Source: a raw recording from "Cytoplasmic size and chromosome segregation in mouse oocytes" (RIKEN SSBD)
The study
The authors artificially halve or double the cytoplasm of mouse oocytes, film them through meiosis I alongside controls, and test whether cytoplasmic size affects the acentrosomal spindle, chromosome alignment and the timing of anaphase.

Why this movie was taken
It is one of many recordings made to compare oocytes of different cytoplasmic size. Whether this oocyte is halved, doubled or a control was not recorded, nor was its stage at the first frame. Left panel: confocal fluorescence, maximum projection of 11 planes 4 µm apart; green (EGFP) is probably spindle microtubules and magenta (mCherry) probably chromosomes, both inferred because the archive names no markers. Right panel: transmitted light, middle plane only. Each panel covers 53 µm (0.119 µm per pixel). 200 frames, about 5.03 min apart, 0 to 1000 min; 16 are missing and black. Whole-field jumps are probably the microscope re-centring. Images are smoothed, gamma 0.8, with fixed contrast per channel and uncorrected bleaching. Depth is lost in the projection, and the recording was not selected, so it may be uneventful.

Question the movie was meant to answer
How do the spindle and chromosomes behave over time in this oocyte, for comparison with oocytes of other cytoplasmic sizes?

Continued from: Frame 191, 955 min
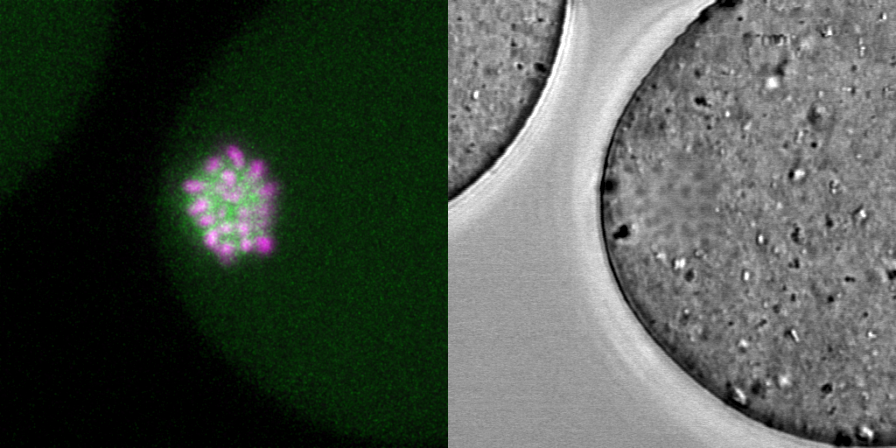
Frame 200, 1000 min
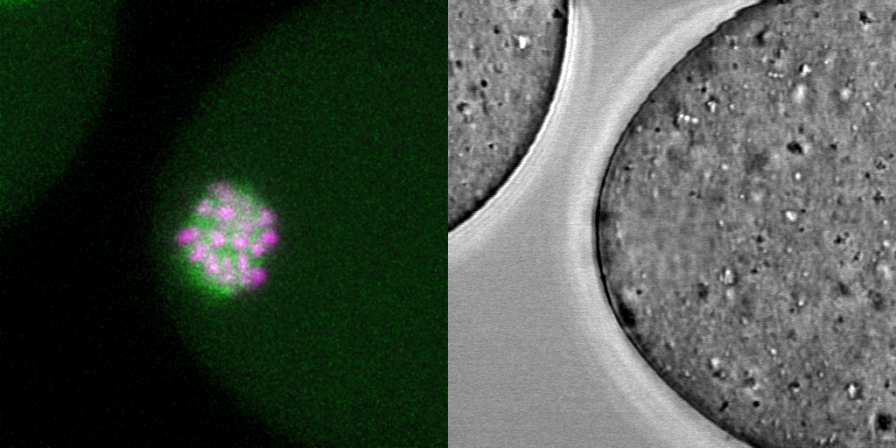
Both oocytes probably end the recording still arrested at metaphase II, about 9 h after anaphase I in the first. The first oocyte's spindle rocks rather than progresses. It tilts by 970 min, when microtubules flank an oblique plate on two sides, then returns nearly face-on by 975 min. The granule-free zone is smooth at 970 min and speckled again at 975 min, fitting a plate that turns out of the middle plane and back. By 990 min the spindle tilts as far again, with microtubule caps on both sides, before easing back to leave a fringe at one side by 1000 min. Rolling or pivoting beneath the cortex could each explain this.

The oblique views show one chromosome band, not two sets, so they support sister cohesion better than the face-on views. At 1000 min the roughly 20 bodies still fill a disc about 12 by 13 µm, some 3 µm from the cortex.

In the neighbour, strong microtubule signal reappears at the field's edge at 995–1000 min, probably part of its spindle; without visible chromosomes, its arrest remains inferred.

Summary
A mouse oocyte resumed meiosis, divided its homologs and probably arrested again at metaphase II. The germinal vesicle was intact at 0 min, still recognisable at 15 min and gone by 25 min. Without centrosomes, microtubules gathered among the condensed chromosomes by 60 min and lengthened into a spindle of about 35 µm by 126 min and 37 µm by 141–151 min, while the bivalents lay scattered along it. The bivalents formed a ragged equatorial band by 231–251 min, compact by 271 min, and still held a plate at 452 min. By 462 min the homologs had parted, presumably after APC/C activated separase. The central spindle narrowed to a knot by 503 min (frame shown), as the polar body closed off.

The retained chromosomes stayed condensed and gathered microtubules again by 563 min. The view then passed to a neighbouring oocyte in a similar stage from telophase I onward. Cell outlines can be followed throughout: the first oocyte is the slightly smaller one that returns alongside from about 623 min. Both oocytes showed bipolar metaphase II spindles beneath the cortex by 754 min. No sister separation was seen through 1000 min, consistent with Emi2-dependent arrest in unfertilised eggs.

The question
The movie answers partly. It gives one oocyte's meiosis I behaviour clearly: envelope breakdown at 15–25 min (the frame at 0 min shows it intact), elongation before alignment (60–151 min), a compact plate from 271 min, and anaphase onset between 452 and 462 min, about 7.1–7.5 h after breakdown. No outlying bivalents or clearly lagging chromosomes were seen at anaphase, though projection could hide them. The frames at 648 and 889 min show metaphase II assembly and alignment.

It cannot show a size effect. The treatment is unrecorded, and the diameter, roughly 57–61 µm, only hints at a halved oocyte. Spindle tilt limits length measurements, and chromosome counts cannot establish correct segregation.

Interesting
1. The meiosis I spindle overshot, reaching about 37 µm at 141–151 min and shortening to about 25 µm at 417 min, when its plate lay edge-on. In sampled frames from three other recordings of unknown treatment, one of them of a similar-sized oocyte, spindles did not exceed about 30 µm before anaphase, so small size alone probably does not explain the overshoot. Bivalent attachment may balance the outward sliding that first stretched it. Moderate confidence, because tilt remains possible. Test by measuring pole-to-pole length in 3D with pole markers, with and without partial kinesin-5 inhibition.

2. The neighbour's polar-body chromosomes formed a band flanked by microtubules at 563–568 min, then loosened by 588 min. A polar body may briefly build a spindle that a tiny cytoplasm cannot maintain. Low to moderate confidence, because rotation could mimic this and the polar body was leaving the middle plane. Test with 3D imaging of polar bodies of different sizes and a CDK1 activity sensor.

3. The two metaphase II spindles turned at different times (754–1000 min), so stage movement alone cannot explain it. Between 759 and 799 min the neighbour's spindle travelled about 40° around its cell while its axis turned about 50° the same way. That fits an oocyte rolling with its spindle, or a spindle sliding along the cortex, better than a pivot in place; other turns could be pivots. High confidence in turning, low in cause. Test by tracking cortical beads in held oocytes, with and without Arp2/3 inhibition.

